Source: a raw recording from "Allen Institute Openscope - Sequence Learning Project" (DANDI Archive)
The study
Head-fixed mice on a running wheel passively watch three 2 s natural movie clips (A, B, C) while two-photon imaging records several visual cortical areas and depths, before, during and after training on the fixed order A-B-C. It asks whether cortical neurons come to predict a learned sequence, and whether this is common to several areas.

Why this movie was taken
It is one excerpt of many, not chosen for what it shows. Awake female mouse 677038 (113 days old, Cux2-CreERT2;Camk2a-tTA;Ai93), with two earlier A-B-C training sessions on record, is 31 min into a training session (repeats 314-324 of 500). GCaMP6f in upper-layer excitatory neurons brightens when a cell fires. The plane is anteromedial visual cortex (AM), 267 µm deep. Left: fluorescence at fixed contrast. Right: the same field as dF/F against each pixel's median in this clip, 0% black to +33% white. 142 frames, about 0.42 s apart, 0-59.26 s; each averages 4 raw frames, so faster changes are blurred. Pixels 1.21 µm. Flickering speckle is noise. Clips run back to back: A starts at -1.2, 4.8, 10.8 s and every 6 s after; B 2 s and C 4 s after each A. Recorded running speed is 0 throughout.

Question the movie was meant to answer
Which cells, if any, change brightness, when, and does this relate consistently to the A, B or C clips?

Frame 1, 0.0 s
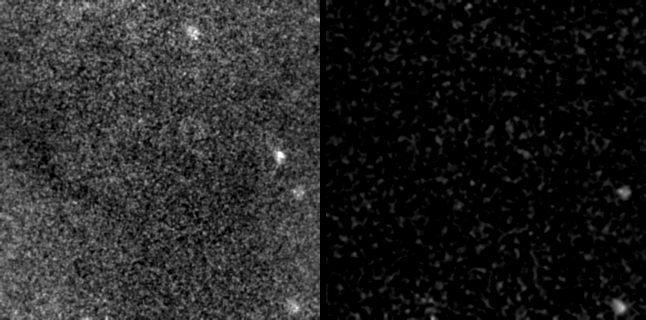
This is layer 2/3 of the anteromedial area, a higher visual area, where Cux2-lineage excitatory neurons combine input from V1 and other visual areas with local recurrent, inhibitory and feedback signals. When one of these cells spikes, calcium enters through voltage-gated channels, binds GCaMP6f and raises its fluorescence within tens to hundreds of milliseconds; the signal then decays over several hundred milliseconds, or longer after a burst. The movie can therefore test whether any cell fires at the same point of the A-B-C cycle each time. Even reliable locking would not by itself show prediction, because a cell may simply be driven by a clip's content.

The mouse is stationary and 1.2 s into clip A. Firing looks sparse: most of the field is dim neuropil and noise, with few distinct somata. Two cells near one edge, one of them in the corner, stand above their own medians in dF/F, so they have probably fired recently, and a spot on the adjacent edge may be weakly raised too. The brightest cell, near the first of these, and another at the far end of the field are bright in raw fluorescence but not in dF/F, so they sit near their usual level, perhaps through high indicator expression or sustained calcium. The dark oblique band is probably a blood vessel's shadow. One frame cannot link the active cells to clip A.

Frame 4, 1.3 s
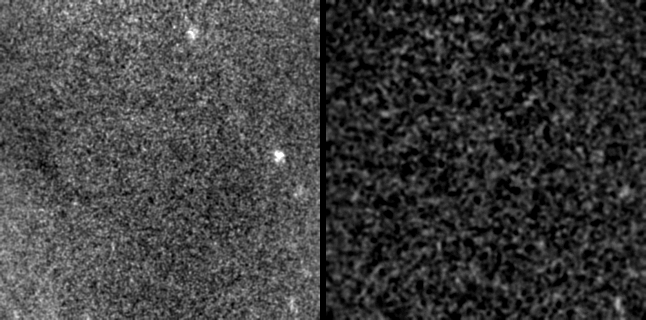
The two edge cells that were active during clip A are quieting as clip B begins. The corner cell is strongest at 0.4 s, still in A, and has fallen to about half of that by 1.3 s. Its neighbour stays up until B onset at 0.8 s, then falls to about 60% by 1.3 s. The two therefore fired out of step, and both declines fit calcium being cleared after firing slows or stops. A faint spot between them at 0.8 s lasts one frame, so I would not call it a response.

About 0.5 s into B, the background rises across the whole field while no new soma stands out. Shared synaptic input could brighten the neuropil of axons and dendrites this broadly, but that signal should follow where the indicator is. Instead, nearly the same brightness is added to the dark vessel shadow, the dim neuropil and the brighter tissue. That is how stray light from the screen would behave, so this rise is probably not a neural response to B.

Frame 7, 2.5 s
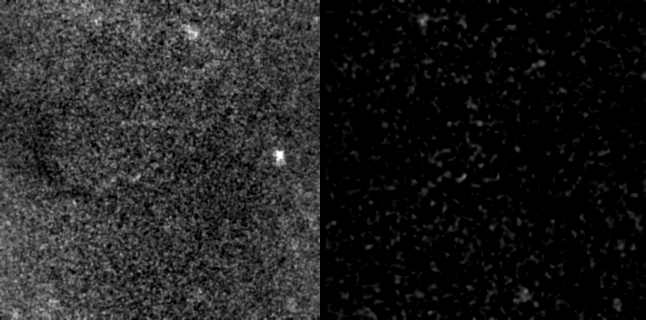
No soma visibly responds to B; the two edge cells that were active in A are still clearing calcium. The corner cell and its neighbour keep a weak excess over their surroundings at 1.7 s, the neighbour also at 2.1 s, even though dF/F no longer separates them well from the raised background. Such a tail fits a burst of several spikes rather than a single spike. Weak patches at two opposite edges at 2.5 s are only beginning, so they cannot yet be called firing.

The field-wide rise of early B reverses before B ends, with dF/F still broad at 1.7 s, weaker at 2.1 s and mostly below the display floor by 2.5 s, about 1.7 s into the clip. The vessel shadow and bright tissue lose nearly equal amounts, so a veil of screen light that changes within the clip explains this better than fading neuropil calcium. The shadow and the thin processes near mid-field, probably dendrites, look sharper because that veil lifts, and need not have moved into focus.

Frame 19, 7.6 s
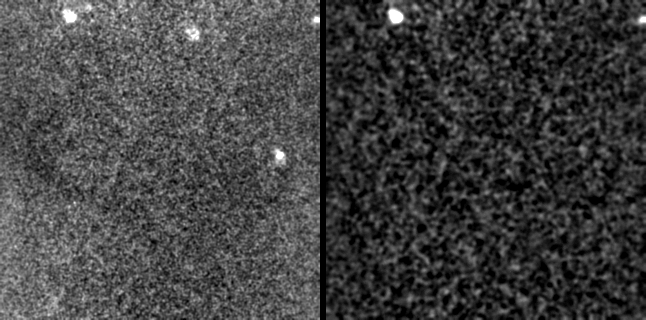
Two cells that stayed quiet during the first B now fire strongly. One lies near the edge beyond the far bright soma; the other is cut off by the field's edge near a corner. The first is already rising at 6.7 s, just before B starts, and both are near the top of the dF/F range by 7.6 s, 0.8 s into B. A burst loading GCaMP6f with calcium is likely, since each rise is local and far exceeds the background change. The early signal means firing probably began in late A, and the absence during the previous B argues against a reliable B response.

The cell lying between the two edge cells that opened the movie fires at the change from B to C: it peaks at 2.9 s, 0.1 s into C, fades over about a second, and rises again in mid-A (5.9 s), so it shows no single preferred clip. The cell just beyond the brightest soma, active at the start, rises with it in that mid-A frame. A small soma or process near the vessel shadow is raised in late C (4.2 and 4.6 s).

The background is higher early in C, A and B and lower late in each, so the earlier rise was not specific to B, as screen light following the clips would predict.

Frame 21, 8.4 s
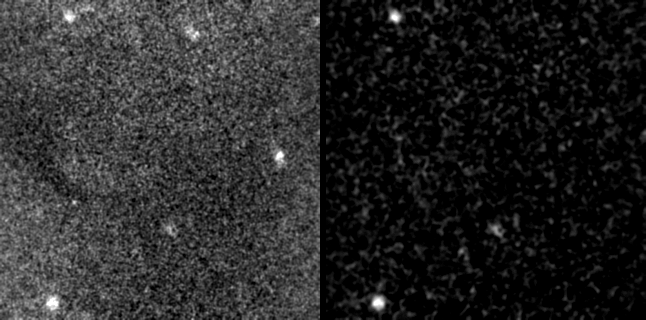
Different cells take over as B runs on, so activity within this clip comes from separate bursts rather than one shared response. The two cells that fired earlier in B are clearing calcium: the one cut off at the edge is a remnant at 8.0 s and gone by 8.4 s, while the fuller soma stays saturated at 8.0 s and then shrinks and dims.

Meanwhile a cell near another corner, not visible at 8.0 s, is at the top of the dF/F range by 8.4 s, 1.6 s into B. So steep and local a rise suggests a burst within the last few hundred milliseconds. A dimmer soma nearer mid-field builds more slowly, faint at 8.0 s and clear at 8.4 s, perhaps from fewer spikes or because it is only partly in focus.

Both rise while the background falls, so stray light cannot explain them. Neither stood out late in the previous B, so reliable locking is not shown. The background's late-B fall does repeat, as screen light tied to the clip would predict.

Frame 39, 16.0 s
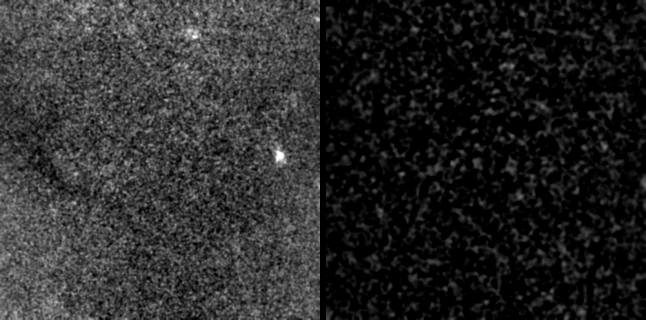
The late-B cell near the corner keeps firing across the change to C, then falls quiet. Its signal holds from 8.4 s and is highest at 9.2 s, 0.4 s into C, so calcium was still being replenished after B ended. It is down to about 60% by 9.7 s, lingers in C and is gone by 10.9 s. The soma near the edge beyond the far bright cell is only a diffuse trace by 9.2 s, and the mid-field soma has vanished.

None of these cells returns in the next B (12.8-14.8 s), although their bursts left signals that outlast a frame several times over. That weakens the case for reliable B responses. A different small soma, near the edge between the two bright cells, rises 0.3 s into C (15.1 s), is about half as strong by 15.6 s and is gone by 16.0 s, as a short burst near C onset would be. Another mid-field soma is weakly raised around the earlier C-to-A change and gone in mid-A.

The background is highest early in B and low in mid-A and late B, so its clip-linked rhythm repeats while somatic firing does not. This again favours screen light.

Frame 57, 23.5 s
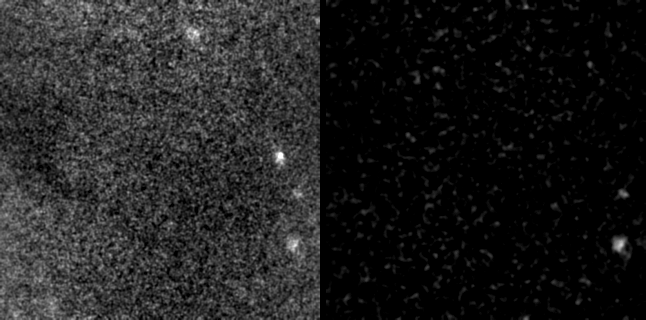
The cell that fired at the B-to-C change at 2.9 s and in mid-A at 5.9 s now fires early in two successive As, so it leans toward A without being locked to it. It is weakly raised at 17.2 s, 0.4 s into A, absent in late A, B and C, then rises from 23.1 s and is much stronger by 23.5 s, 0.7 s into the next A. The larger signal suggests more spikes. It was silent in the A that began at 10.8 s, so locking to A would have to be unreliable. The cell just beyond the brightest soma, active at the start of the movie, brightens with it at 23.5 s but not at 17.2 s.

A mid-field cell shows no such preference. It is brightest at 16.8 s, right at the change from C to A, still raised at 17.2 s and quiet by late A. It then returns at the same place just after B onset (18.9 s) and is strong again in mid-B (19.8-20.2 s). A third, weaker cell is raised only at 16.8 and 17.2 s.

The background rises in early B and early C and falls in late A and late C, so its rhythm repeats independently of these cells.

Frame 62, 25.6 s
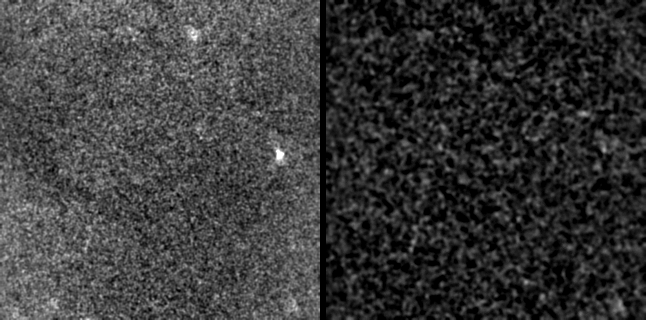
The edge cell that fired early in A finishes its burst as A ends. It climbs further to a peak at 24.0 s, 1.2 s into A, falls to less than half by 24.4 s and is only a weak remnant at B onset (24.8 s). Firing probably stopped soon after mid-A, with calcium then extruded and buffered. The drop is just as clear against the cell's immediate surroundings, so the falling background does not create it. Its neighbour beside the brightest soma has mostly faded by 24.0 s, so the two shared only the start of the event. Three As with a rise (5.9, 17.2 and 23.5-24.0 s) make A this cell's commonest clip so far, but it also fired at the start of C at 2.9 s.

No soma clearly answers B. Faint patches at 25.6 s barely exceed the noise. Instead, the background jumps across the field by 25.2 s, 0.4 s into B, and stays up at 25.6 s. The step adds almost the same brightness to the vessel shadow as to bright tissue, which points to screen light rather than neuropil calcium.

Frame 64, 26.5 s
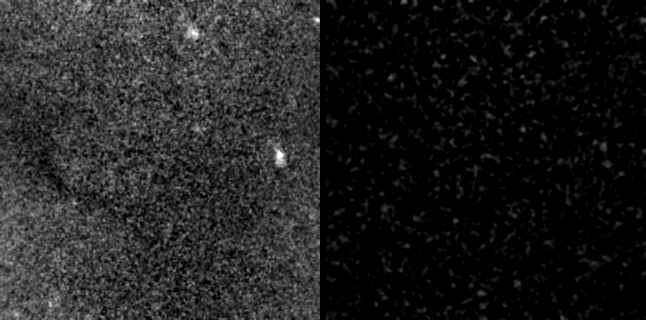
One cell probably fires in the second half of this B: the soma cut off by the field's edge near a corner, which also burst in the B at 7.6 s. It rises against its immediate surroundings at 26.1 s, 1.3 s into B, when its spot appears in dF/F too, and remains bright at 26.5 s. The rest of the field stays aligned and no other soma changes with it, so firing explains it better than tissue shifting back into view. It was quiet in the Bs between, so its two B events are not a reliable response, and it now fires later in the clip than before.

No other soma repeats the strong late-B rises seen at 8.4 s, and the edge cell that fired in early A stays quiet. Those earlier bursts look like occasional firing.

The background again falls during B, slightly by 26.1 s and then mostly below the display floor by 26.5 s, by nearly equal amounts in dark and bright tissue. This matches the late-B falls at 2.5 and 8.4 s and fits screen light that follows the clip.

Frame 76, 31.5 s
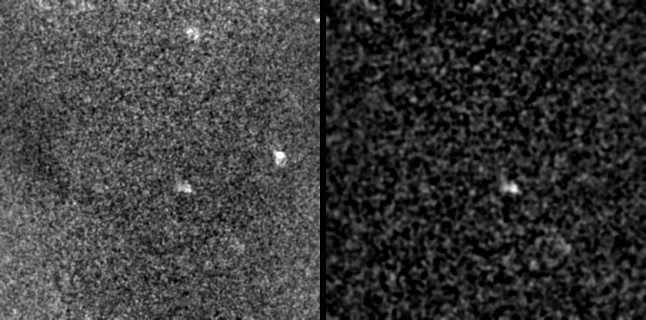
One mid-field neuron is building up calcium across a clip boundary, so its activity does not follow a single clip. It sits at the same place as the neuron that fired at A onset and in B at 16.8-20.2 s, so it is probably the same cell. It is barely detectable at 28.2 s, late in C, weak 0.2 s into A, strong from 29.8 s, highest at 30.7 s and still strong at 31.5 s, 0.7 s into B. GCaMP6f would normally decay well within that time, so the cell probably keeps firing or bursts repeatedly. It stands out at 30.7 s when the background is low, so stray light cannot explain it.

The candidate A response weakens: the same edge cell now fires in C, at 27.3 and again at 28.2 s, fades by 29.0 s and stays silent through this A. Another small soma, between the brightest cell and a corner, appears at 30.3 s, late in A, and carries on into B, more diffuse by 31.5 s. A cell cut off by the edge at the corner rises briefly in mid-A (29.4-30.3 s).

The background again rises early in C, A and B and falls late in C and A, independently of these cells.

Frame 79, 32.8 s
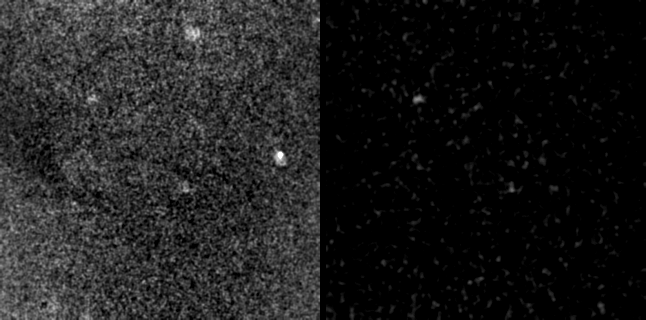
The mid-field neuron that built up calcium from late C through A is now clearing it, so its firing probably slowed in B. It declines gradually, still at about 80% of its 31.5 s level at 31.9 s, a little lower at 32.4 s and under half at 32.8 s, as B gives way to C. This slow fall against its surroundings suggests that some firing continued into mid-B. Its earlier activity at A onset and in B (16.8-20.2 s) was briefer, so neither the timing nor the length of its events is fixed by a clip.

The soma that appeared late in A is compact again at 31.9 s and nearly gone by 32.4 s; its activity therefore spanned A and B, and the diffuse look at 31.5 s was probably the raised background. Another small cell, toward the vessel shadow, emerges at 32.8 s in raw fluorescence too, so it has probably just fired; one frame cannot confirm this.

The late-B background fall recurs. The brightest cell keeps its usual shape and place, so focal movement is not needed to explain these changes.

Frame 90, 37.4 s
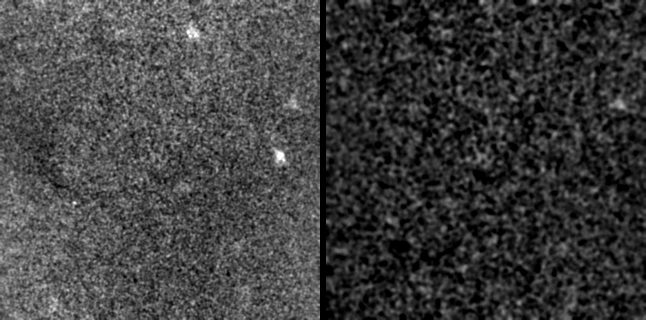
The strongest event here comes just after B onset, when a small soma near the edge between the two bright cells bursts. It is not visible at 36.6 s, saturates the cell at 37.0 s, 0.2 s into B, and is well under half as strong by 37.4 s, so firing probably began around the A-to-B change. The same place lit up 0.3 s into C at 15.1 s, so the cell is not tied to B.

One neuron between the brightest soma and the nearest corner carries raised calcium from C into A. It is the soma that was active from late A into B at 30.3-31.9 s. It is a diffuse patch 0.8 s into C and a faint ring at 34.5 s, as expected when GCaMP6f is excluded from the nucleus, then bright and compact at 35.7 and 36.1 s and weak by 36.6 s. A few spikes followed by a stronger burst is likely.

The mid-field neuron reappears in the second half of A (36.1 s), and the cell cut off by the edge near a corner flashes at 35.7 s. A smaller soma or process beside the far bright cell rises in early A. The cell toward the vessel shadow is gone by 33.6 s.

The background again peaks early in C and B while different cells fire.

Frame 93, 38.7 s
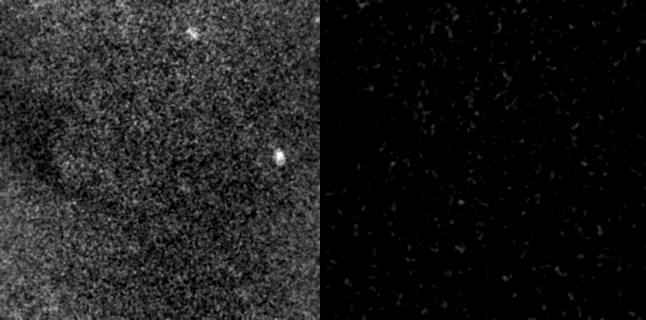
The recurrent mid-field neuron fires again in mid-B while the small soma near the edge falls quiet, so this B holds separate, staggered events rather than a shared response. The edge soma, which burst just after B onset, is only a trace by 37.8 s and gone by 38.2 s, as calcium clearance would predict. The mid-field neuron, already active late in the preceding A, is raised at 37.8 s, 1.0 s into B, holds as a compact spot at 38.2 s and almost vanishes by 38.7 s.

It occupies the place that lit up in B at 18.9-20.2 s and from A into B at 29-32.8 s, so it is probably one cell; the soma seen in B at 8.4 s lay elsewhere. It has therefore fired in three of the last four Bs. It was silent in the B at 24.8 s and in the first three, and it also fires in A, so this is a weak tendency rather than a reliable response.

The background drops slightly by 38.2 s, then abruptly below the display floor just before C, by almost the same amount in shadow and bright tissue, as screen light would.

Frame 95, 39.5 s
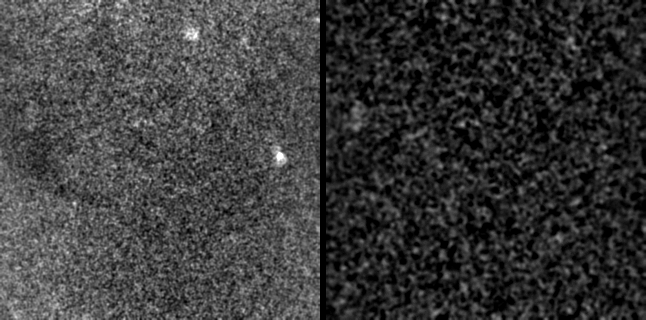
No soma fires clearly as B gives way to C, so this interval adds no sign of a C-onset response. The mid-field neuron from mid-B stays quiet, as expected once its calcium has cleared.

The one local event is a diffuse patch at the edge of the field beside the vessel shadow. It appears 0.3 s into C and is weaker 0.7 s into C. It exceeds its immediate surroundings even after the field-wide rise is taken away, so stray light alone does not make it. It is broader and softer than the somata seen elsewhere, which suggests an out-of-focus cell or a local patch of active neuropil. It did not rise comparably at earlier C onsets, so it is not an established response to C.

The background jumps across the field by 39.1 s and holds at 39.5 s, repeating the early-C rise. The step is almost equal in the vessel shadow and in bright tissue, as screen light would be.

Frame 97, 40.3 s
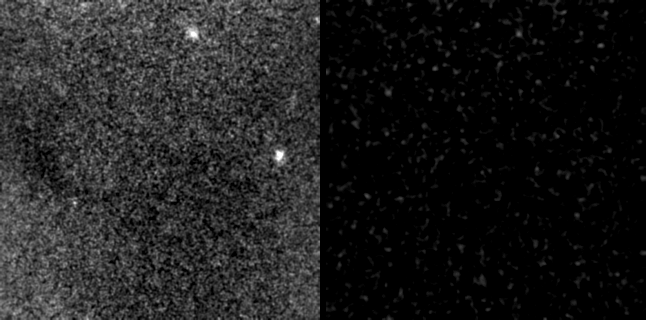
No soma visibly fires through the middle and later part of this C, so the local activity is fading rather than building toward the next A. The diffuse patch beside the vessel shadow keeps only about a third of its early-C excess over its surroundings at 1.1 s into C and is indistinguishable from noise by 1.5 s. Because this loss is measured against nearby tissue, it is separate from the background fall and fits calcium clearing over about a second in an out-of-focus cell or neuropil patch.

The background falls in two steps, partly by 39.9 s and then mostly below the display floor by 40.3 s, repeating the mid-to-late-C decline while the clip is still running. Screen light following clip content remains the likeliest cause. The brightest cell stays bright without a dF/F rise. Strong somatic firing at this depth remains sparse and not tied to C.

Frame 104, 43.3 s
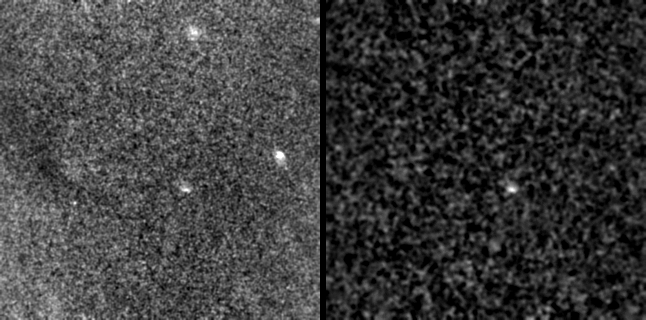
Three neurons take brief turns as A runs into B, so firing again looks staggered rather than locked to one clip. A cell near the edge by the upper end of the vessel shadow is raised 0.4 s into A and gone by 1.2 s, when a second cell farther into the field stands out. That one is only a streak by 42.4 s, as expected after a short burst and calcium clearance. It lies where a spot appeared at the B-to-C change at 32.8 s, so that event was probably real firing too, in a different part of the cycle.

The recurrent mid-field neuron then appears faintly at 42.9 s and brightens into a compact spot by 43.3 s, 0.5 s into B. Its first signal comes about 0.1 s after B onset, so firing may have begun at the end of A. The position matches its events in three earlier Bs, but those peaked at other phases and one B between them was silent.

The edge cell that fired in early A at 17.2 and 23.5 s stays silent through this A, further weakening that candidate. The background rises in early A, sinks late, and jumps only after 42.9 s. The mid-field cell emerges before this jump, so stray light cannot explain it.

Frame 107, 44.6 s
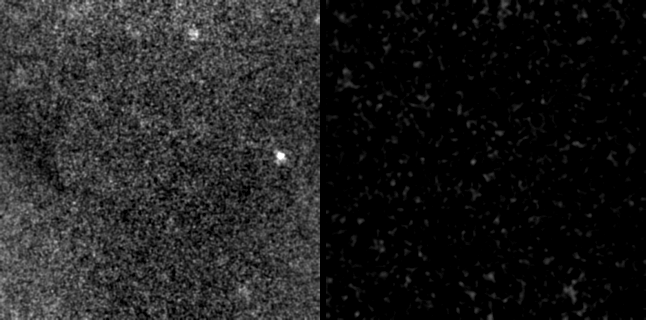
The mid-field neuron's early-B event is brief: its signal falls to a broad, weak patch by 43.7 s, 0.9 s into the clip, and is lost in the background by 44.1 s. A short burst followed by calcium clearance is likely. The field stays aligned through these frames, so sideways movement does not explain the loss.

A small soma near the edge, beyond the brightest cell, rises weakly at 43.7 s and is gone by the next frame. It is the edge cell that fired in early A at 17.2 and 23.5 s and in C at 2.9 and 27.3 s, so its events have now fallen in all three clips. A diffuse patch near another edge stands slightly above the dark background at 44.6 s, perhaps the start of activity in an out-of-focus cell.

No strong burst appears late in this B, unlike at 8.4 s. The background dips, then drops sharply by 44.6 s by similar amounts in the vessel shadow and bright tissue, repeating the late-B fall without matching somatic firing.

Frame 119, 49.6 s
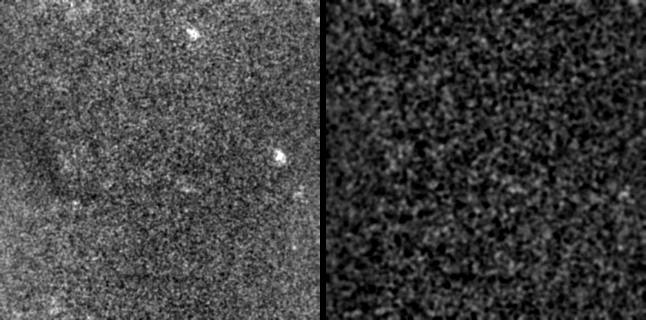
The cell behind the diffuse edge patch at 44.6 s stays intermittently active from late B through C and A, so it follows no single clip. It is strongest as a compact soma 0.2 s into C (45.0 s), fades through 45.4 s, is almost lost by 46.2 s, returns late in C (46.7 s) and is still above the dark background at 48.8 s. That outlasts one GCaMP6f decay, so repeated small bursts are likely. In the same frame as its peak, the cell by the upper end of the vessel shadow fires again; it last rose early in A at 41.2 s, so it too changes clip.

The recurrent mid-field neuron is active from late C (46.7 s), strongest late in A (48.3 s) and weak by B onset, so it shows no B-onset response here. Small spots near the edge between the two bright cells (45.4 s) and in a corner (47.1 s) each stand out in only one frame, so firing is unconfirmed. The cell just beyond the brightest soma, last clearly active in A at 23.5 s, begins to rise at 49.6 s, 0.8 s into B.

The background rises in early C, A and B and sinks late in C and A, as screen light would.

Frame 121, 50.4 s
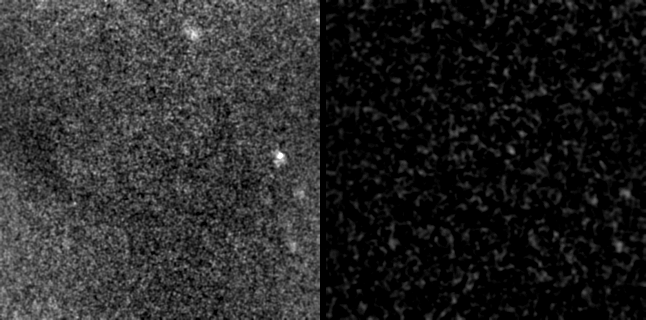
The small cell just beyond the brightest soma probably fires a short burst in mid-B. It is weak at 49.6 s, peaks as a compact spot at 50.0 s, 1.2 s into the clip, and is dimmer but still visible at 50.4 s. This rise and decay, also present in raw fluorescence and peaking while the background falls, fits a short burst followed by calcium clearance rather than stray light. The position matches the cell that was active as the movie began in A and again in A at 5.9 and 23.5 s. It stayed quiet through every B from 6.8 to 42.8 s, so this B event looks like one more occasional burst.

The recurrent mid-field neuron, active since late C, lingers at 50.0 s and is lost by 50.4 s, just before C. The edge cell farther along, which fired earlier in A and in C, is weakly raised at 50.4 s.

The late-B background fall recurs. Both persistently bright cells hold their positions without a dF/F burst, so these small signals do not need a focal shift to explain them.

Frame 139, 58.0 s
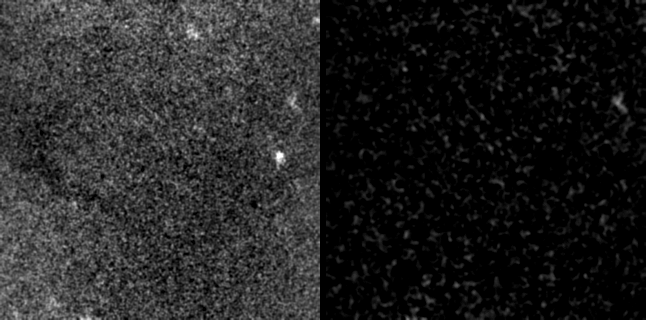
The cell just beyond the brightest soma fires in mid-B for a second cycle running, peaking at 55.9 s, 1.1 s into the clip, against 1.2 s last time. It is fading by 56.3 s. Two matches make it the best B candidate so far, but it was quiet in seven earlier Bs and fired in A at 5.9 and 23.5 s, so a chance run is possible.

A neuron between the brightest soma and a corner is active alongside it. Undetected in late A, it is bright 0.7-1.1 s into B, and still clear 0.4 s into C (57.2 s) before it is gone by 58.0 s. So slow a loss suggests firing continued to the end of B. The same place lit up late in A at 30.3 s and from C into A at 33.6-36.6 s, so it has no fixed clip.

The recurrent mid-field neuron is weakly raised at 55.9 s, and a small soma at the edge between the bright cells at 55.5 s. A cell cut off by another edge fires late in B (56.3 s) and lingers into C, and the edge soma that burst at 37.0 s rises 1.2 s into C.

The background is high early in C, A and B and low late in A and B, again independently of these cells.

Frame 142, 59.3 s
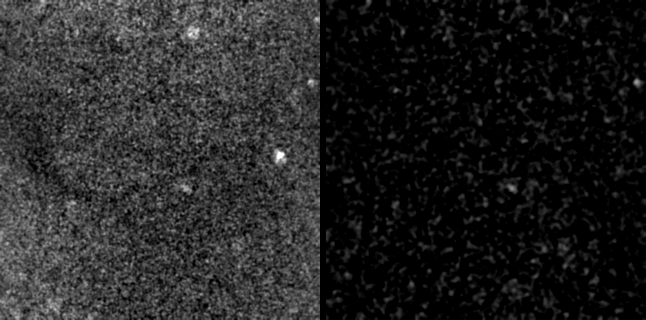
Three neurons take turns as C gives way to A, so the movie ends as it ran, with sparse, staggered firing. The elongated soma near the edge on the brightest cell's side becomes compact and brighter at 58.4 s, 1.6 s into C, fades by 58.8 s and is gone by 59.3 s. A short burst followed by calcium clearance is likely. It lies where a soma fired early in C at 15.1 s and just after B onset at 37.0 s, so this cell changes both clip and phase.

The recurrent mid-field neuron stands out at 58.8 s, about A onset, and is weaker at 59.3 s. A faint raw trace at 58.4 s suggests that firing may have begun in late C. A smaller soma at the very edge between the two bright cells is raised at 58.8 and 59.3 s while the background falls, so stray light cannot explain it. The same spot rose in A around 30.3 s and in B at 55.5-56.3 s, so it also prefers no single clip.

The background rises around A onset, then declines. Across these cycles that rhythm repeats as screen light would, whereas no neuron shows consistent locking to A, B or C.

